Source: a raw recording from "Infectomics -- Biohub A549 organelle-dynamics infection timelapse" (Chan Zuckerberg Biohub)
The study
Live A549 human lung adenocarcinoma cells carrying fluorescent organelle reporters are imaged over time on Mantis, a combined label-free and light-sheet microscope, uninfected or after Zika or dengue virus is added. The collection pairs organelle, infection-sensor and label-free images across many fields.

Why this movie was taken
It is one of 12 dengue fields (MOI 5, wells B2 and C4) filmed with this marker, alongside 12 uninfected fields; this one is from well C4. It was not chosen for what it shows and may be uneventful. Top panel: fluorescence; green is SEC61B (endoplasmic reticulum), magenta is an mCherry viral infection sensor. The record does not explain the sensor; from general knowledge, this kind is anchored in the ER and changes location when cut by the viral protease. Bottom panel: label-free phase of the same field, one plane. 0.182 µm per pixel; 50 frames, 26.6 min apart, 3.5 to 25.24 h after infection. Frames 33 and 40 are empty (black). Fluorescence is a projection that may not span the whole cell depth, shown with gamma 0.7 and fixed contrast; bright parts can saturate. Bleaching, drift and focus are uncorrected.

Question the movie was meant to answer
Do the ER marker, the infection sensor and the cells' form change over this period, and if so when and in which cells?

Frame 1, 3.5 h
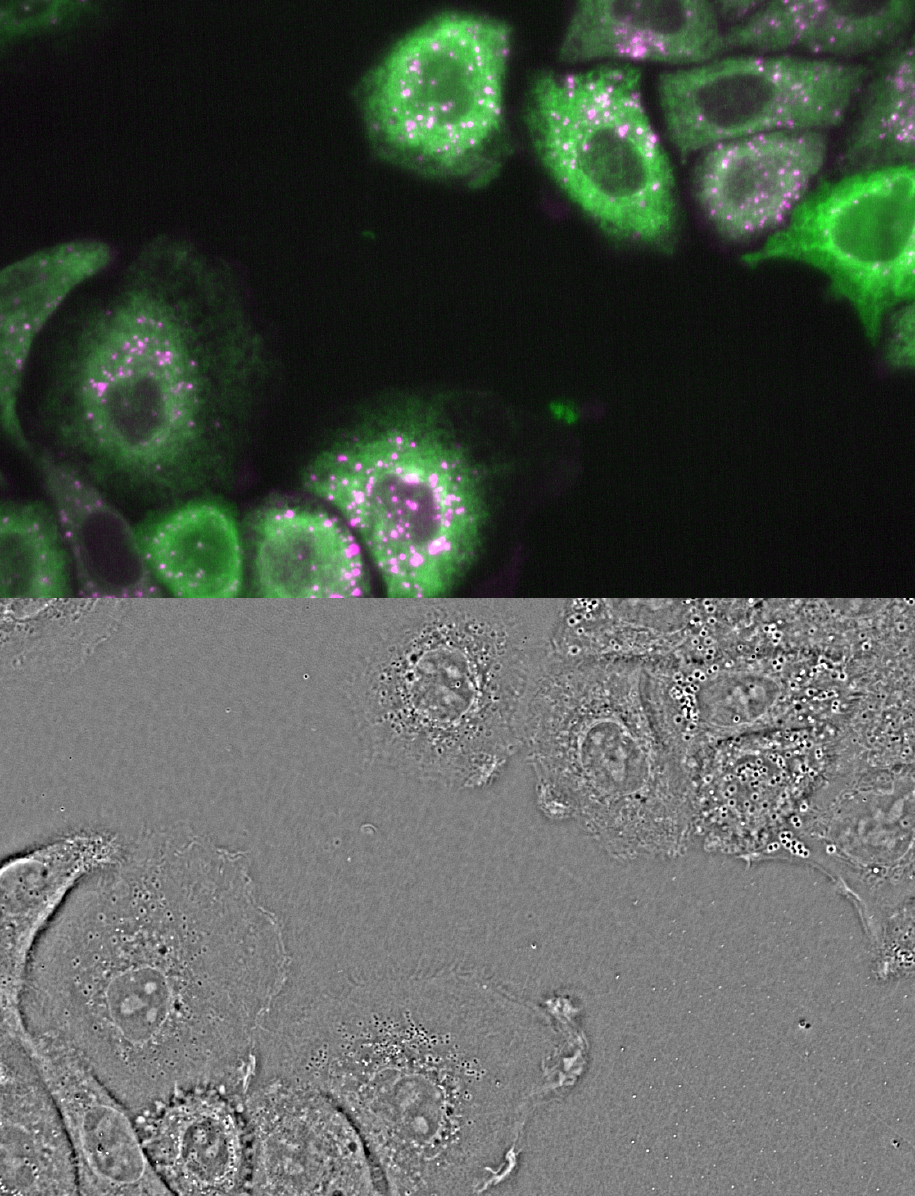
These A549 lung epithelial cells carry SEC61B, a subunit of the ER protein-import channel, so its signal maps the membrane that dengue will exploit. In other work, dengue RNA is translated at the ER into one polyprotein, cut partly by the viral NS2B-NS3 protease. The sensor's design is not recorded, but a published reporter of this kind is ER-anchored and loses its fluorescent part to the nucleus when that protease cuts it (PMC9640912). A lasting move into nuclei would therefore suggest active protease.

At 3.5 h the cells look healthy. The ER is dense around each nucleus and thins to a faint meshwork in the spread lamellae of the two large cells beside the open space. SEC61B level varies severalfold between neighbours, probably through unequal reporter expression. The sensor has two pools: a diffuse one that follows the ER and rims some nuclei, probably the intact anchored form, and bright cytoplasmic puncta. Uninfected cells carry similar puncta, so these are not evidence of cleavage; they are probably mCherry held in lysosomes or aggregates. Most nuclei are darker than their cytoplasm, but in two touching cells at the lower edge the nucleus is already about as bright. Phase shows intact nuclei with nucleoli, ruffled free edges, and refractile granules, probably lipid droplets or lysosomes, crowding some upper cells. This early, viral protein is probably still scarce.

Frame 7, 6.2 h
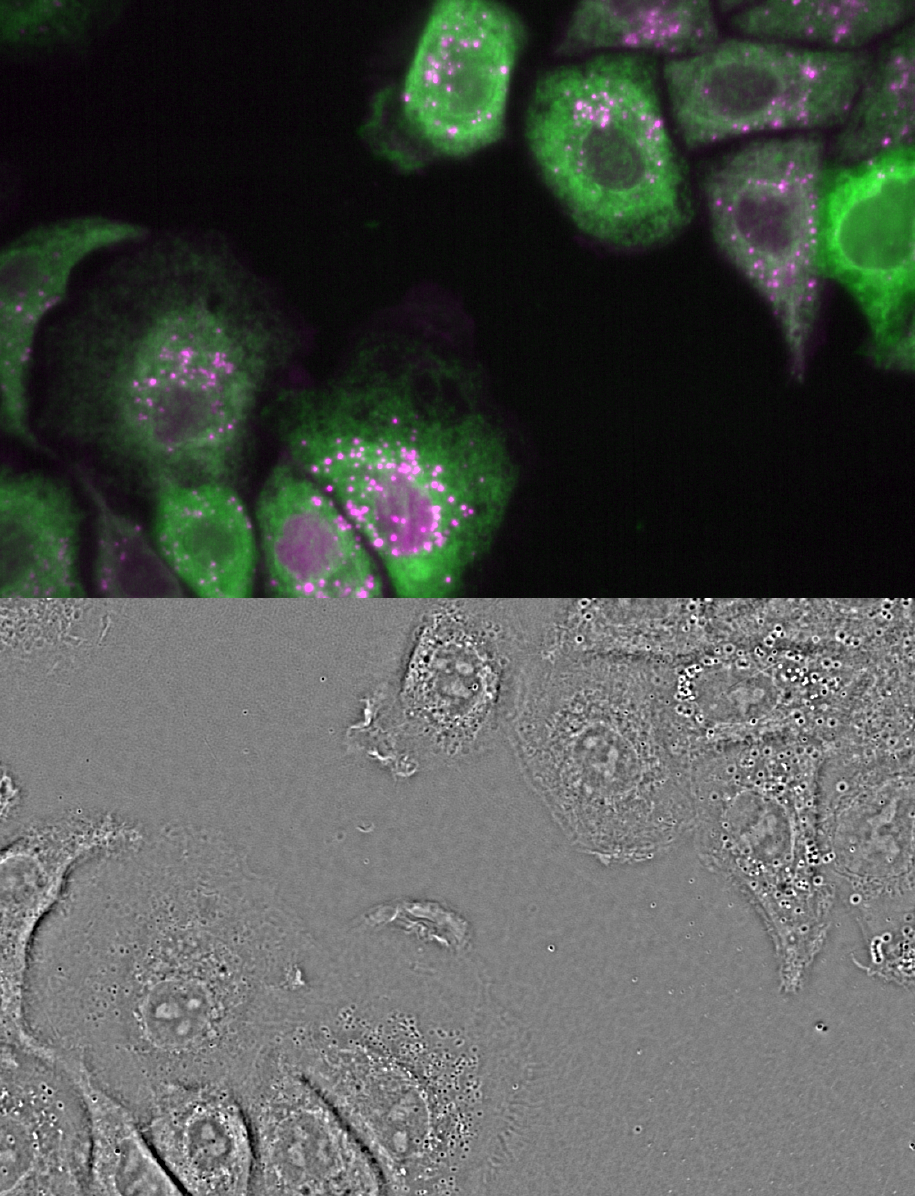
Two neighbouring cells at the lower edge are now gathering the sensor in their nuclei: the large puncta-rich cell and the smaller one pressed against it. A diffuse nuclear signal builds through the interval and is clear in both by 6.2 h, when the smaller cell's nucleus is over twice as bright as its cytoplasm. Because it is smooth and nucleus-shaped, overlying puncta cannot explain it. Dengue protease is probably freeing mCherry from its ER anchor. Uninfected cells with the same sensor keep dark nuclei, which makes simple leakage unlikely, although this is early: a published reporter of this kind began to move at about 8 h on average (PMC9640912). Most other nuclei stay dark, so the response is uneven between cells, as expected if they were infected at different times or levels.

The ER shows no matching collapse or clustering, and both nuclei keep visible nucleoli. Motility continues: the larger cell redirects its ruffling lamella, with ER mesh spreading into it, while a granule-rich cell of the upper cluster stretches into a tapered protrusion. Such movement is normal for A549 cells and says little about infection.

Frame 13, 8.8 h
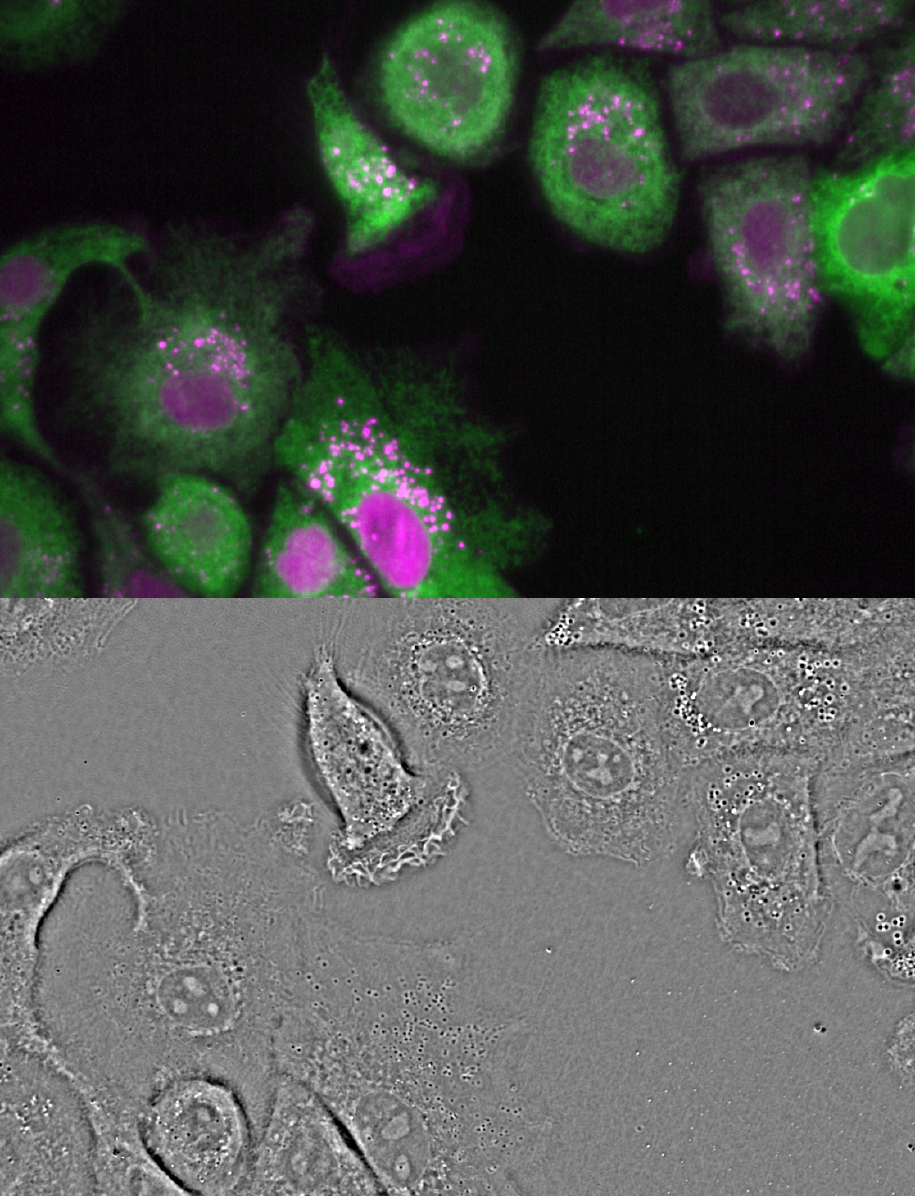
Sensor redistribution is spreading through the field, with each cell on its own schedule. The puncta-rich lower cell leads: its nuclear signal climbs steadily and now rivals its puncta, with its smaller neighbour close behind. In the large spread cell the nucleus becomes brighter than the cytoplasm from about 7 h. By 8.8 h the crescent-shaped cell beside it and the formerly tapered cell of the upper cluster also show nuclear signal. The small lower cell and the strongest SEC61B expresser turn too: their nuclei are faint because they hold little sensor, but already two to three times brighter than their cytoplasm. Dengue protease is probably freeing mCherry as viral protein accumulates; nuclei in uninfected fields stay dark, so leakage is unlikely. A staggered spread fits variable timing of infection at MOI 5. Meanwhile the diffuse ER sensor begins to fade while puncta persist, so the nuclear pool probably comes mostly from the ER-anchored sensor.

The ER still spreads into lamellae without clustering, and nucleoli remain distinct. Cells stay motile: the tapered protrusion retracts, and a new cell crawls in. Its ruffled front excludes SEC61B but carries faint sensor signal. Ruffles of uninfected cells do the same, so this haze is not a sign of cleavage.

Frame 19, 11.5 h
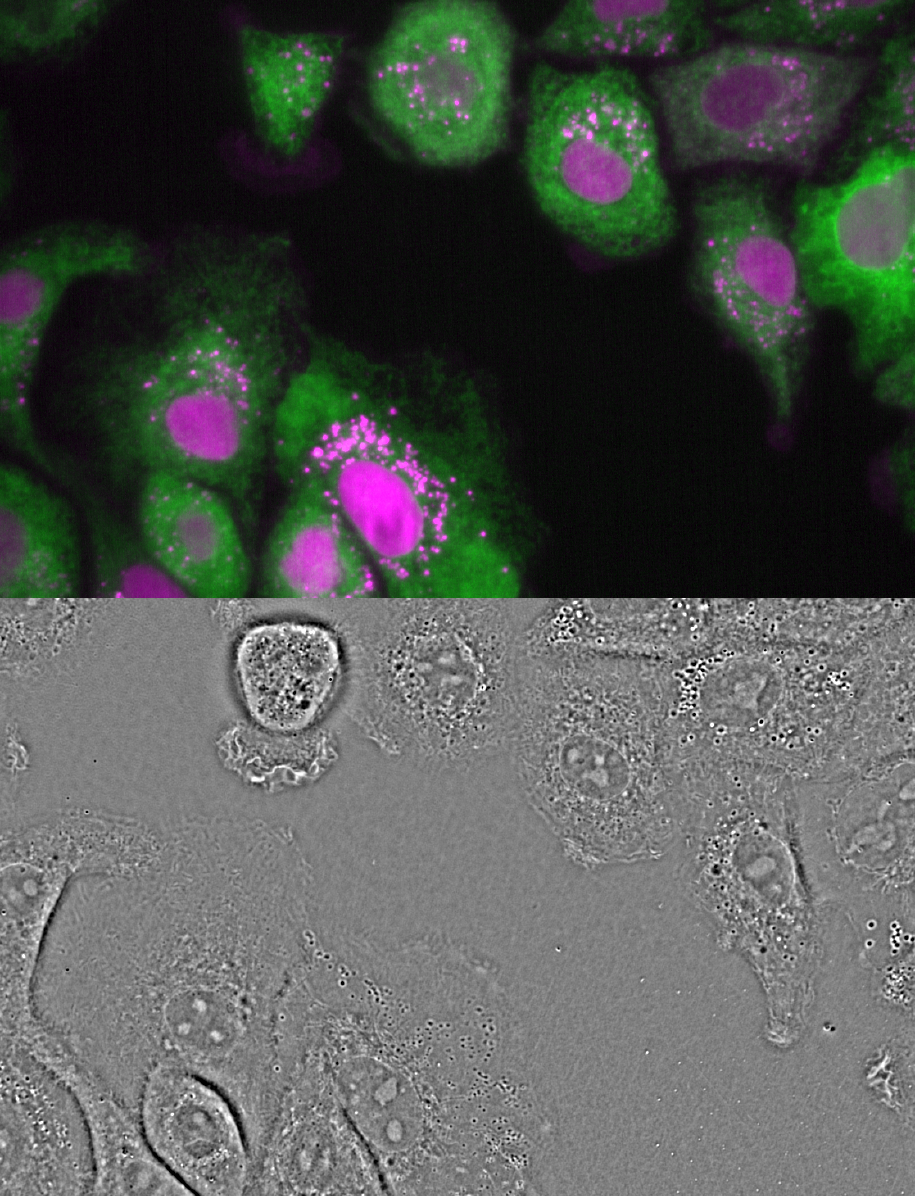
Nuclear build-up of the sensor is now the rule: freed mCherry is entering nuclei faster than it is lost. In the large spread cell, the formerly tapered upper cell beside the expresser, the small lower cell and the strongest SEC61B expresser, the nucleus is now clearly brighter than the cytoplasm, about five to six times in those measured, even though the last two hold little sensor overall. The round upper cell and the granule-rich cell at the top of the cluster lag, at less than twice. The diffuse cytoplasmic sensor has fallen to little over half its starting level across the field, whereas in uninfected fields it stays level and nuclei stay dark. Transfer from ER to nucleus, as expected of protease cleavage, explains both changes better than leakage. The lead cell's nucleus now saturates the display, so its plateau cannot be judged. Earlier in the interval the signal there spared a patch matching a nucleolus in phase, which supports true nucleoplasmic mCherry.

Puncta look fainter in some cells, but they dim similarly in uninfected cells, so this need not be viral.

In the lead cell, SEC61B forms a smooth dense patch on one flank from about 9.3 to 9.7 h, which persists. This could be early ER remodelling or simply thicker cytoplasm. Nucleoli remain visible. The crawling cell rounds, reverses repeatedly and shows no clear nuclear sensor.

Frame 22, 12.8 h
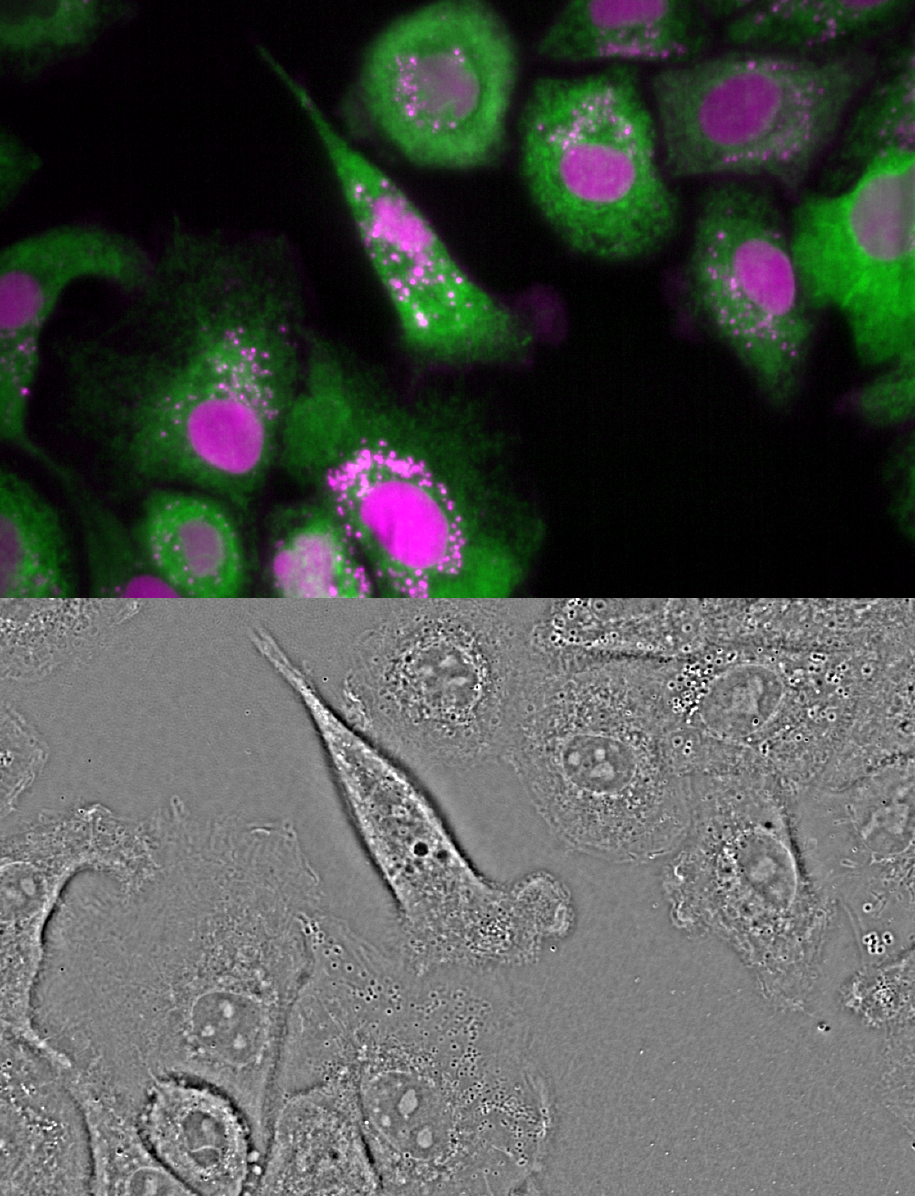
The crawling cell breaks out of its rounded state and migrates fast, laying down a broad ruffling front while a long, thin rear stays attached behind it. As it stretches and flattens, a nuclear sensor pool emerges, hinted at 12.4 h and clear by 12.8 h among its puncta. Protease cleavage may have risen just now, but rounding could have hidden an existing pool, so the onset is uncertain. Its SEC61B-poor front keeps a faint sensor haze, as ruffles of uninfected cells also do, so the haze says nothing about cleavage.

The large spread cell's nucleus barely brightens, so its rise is already slowing. The round upper cell and the granule-rich upper cell now catch up: in both, the nucleus reaches about three times the cytoplasmic level as their diffuse cytoplasmic sensor thins. In the lead cell, puncta draw into a tighter cap and ring around the nucleus, probably by transport toward the cell centre. Its dense flank ER patch dims and blurs by 12.8 h, favouring shifting cytoplasmic thickness over stable viral remodelling. Nucleoli remain visible, and the upper tapered cell broadens as its protrusion shortens, so motility is intact.

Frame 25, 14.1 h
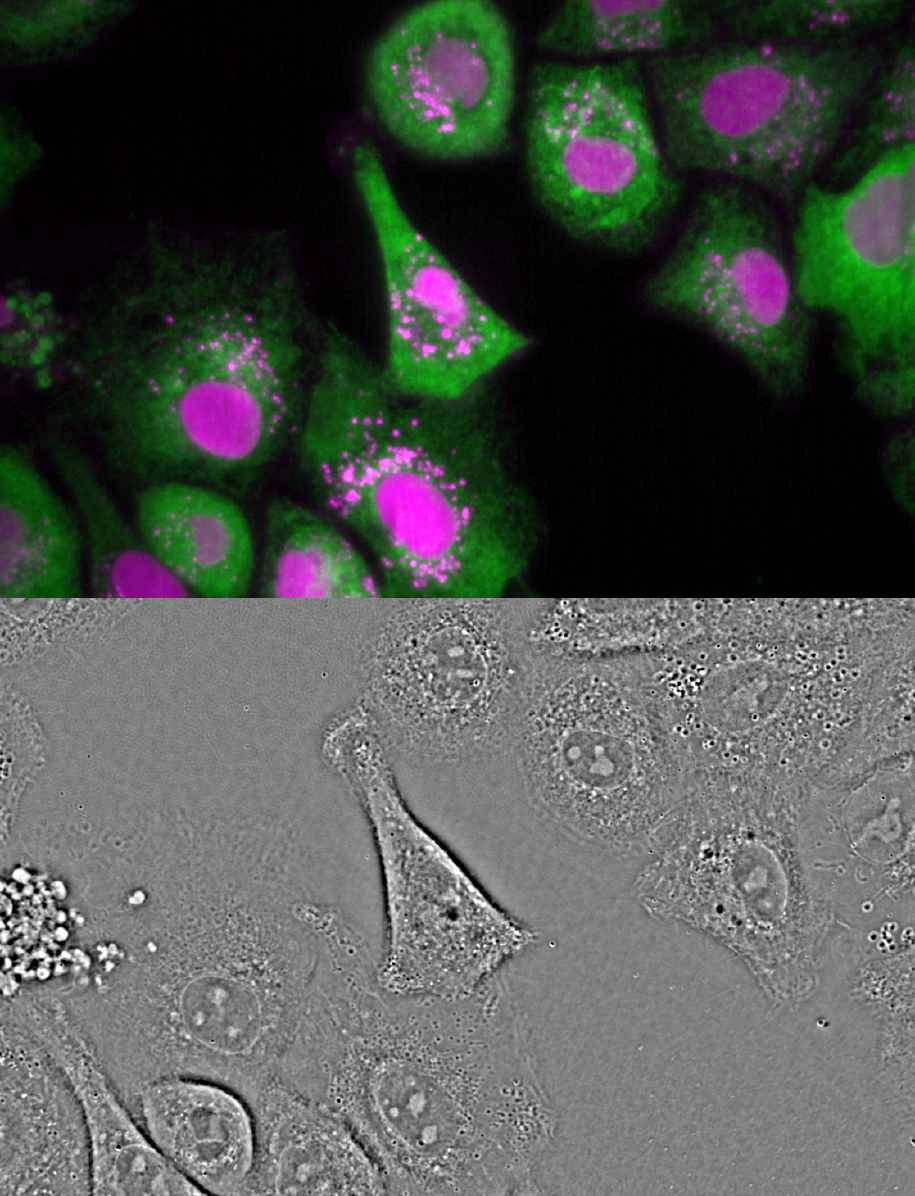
The crescent-shaped cell dies abruptly, probably by apoptosis. At 13.3 h it is still spread, with a nuclear sensor pool; by 13.7 h it has collapsed into a cluster of refractile blebs, leaving a detached scrap where its arm lay. Actomyosin contraction typically drives such blebbing in apoptosis. SEC61B remains in many blebs, so ER is carried into them rather than lost at once. Dengue is a plausible trigger: I saw no such blebbing collapse in two uninfected fields imaged the same way, which makes light stress alone less likely. The lead cell has far more nuclear sensor and keeps intact nucleoli, but sensor brightness also depends on how much each cell expresses, so it is a poor guide to infection load.

The migrating cell reverses: its thin rear retracts and becomes a ruffle by 13.7 h while its old front shrinks to a point. Its nuclear pool sharpens and reaches the lead cell's near-saturated level. The lead cell's puncta cap loosens, so that clustering was reversible. Its small neighbour briefly shows ER-excluding vacuoles, largely gone by 14.1 h. Surviving cells show no sustained ER collapse.

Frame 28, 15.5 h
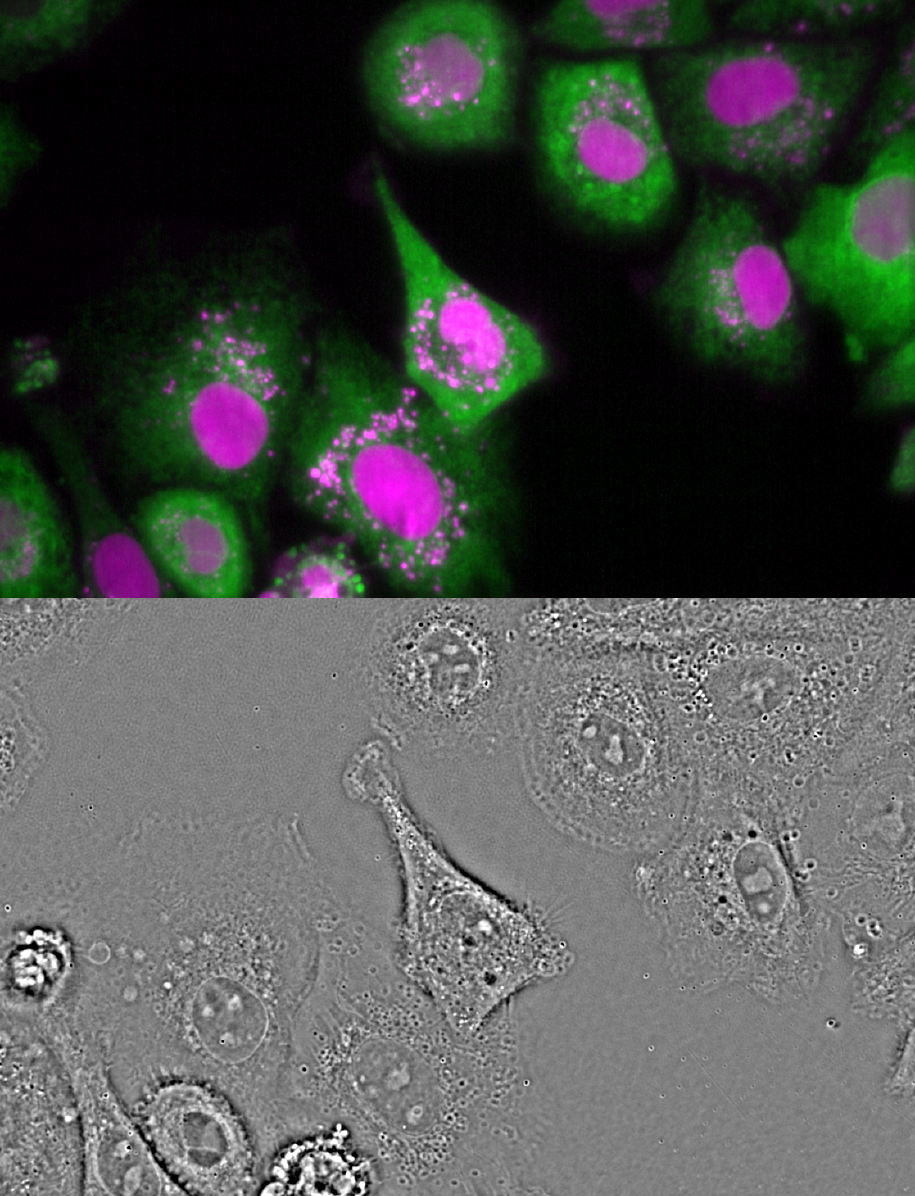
The small neighbour of the lead cell now dies, making it the second death among cells with nuclear sensor. It was still spread at 14.1 h and had collapsed into refractile blebs by 14.6 h, probably by apoptosis. SEC61B concentrates in some blebs while others carry mainly sensor, suggesting that ER and freed mCherry are partitioned unevenly. Its earlier vacuoles may have been a stress sign. It was among the first cells to respond, yet the lead cell survives with more nuclear sensor and intact nucleoli, so dengue-induced death is plausible but not set by sensor level alone. The crescent-shaped cell's remains compact into a small ball.

In the lead cell, SEC61B begins to gather into small bright dots around the nucleus, faint at 14.6 h and clear by 15.5 h. The far brighter sensor puncta of earlier hours had no such SEC61B signal, so bleed-through does not explain them. This could be ER entering lysosomes, or local ER remodelling.

The migrating cell pushes a ruffle from its pointed side by 14.6 h, then weakens it, while its thin opposite end regrows a small one by 15.5 h. Other survivors show no sustained ER change.

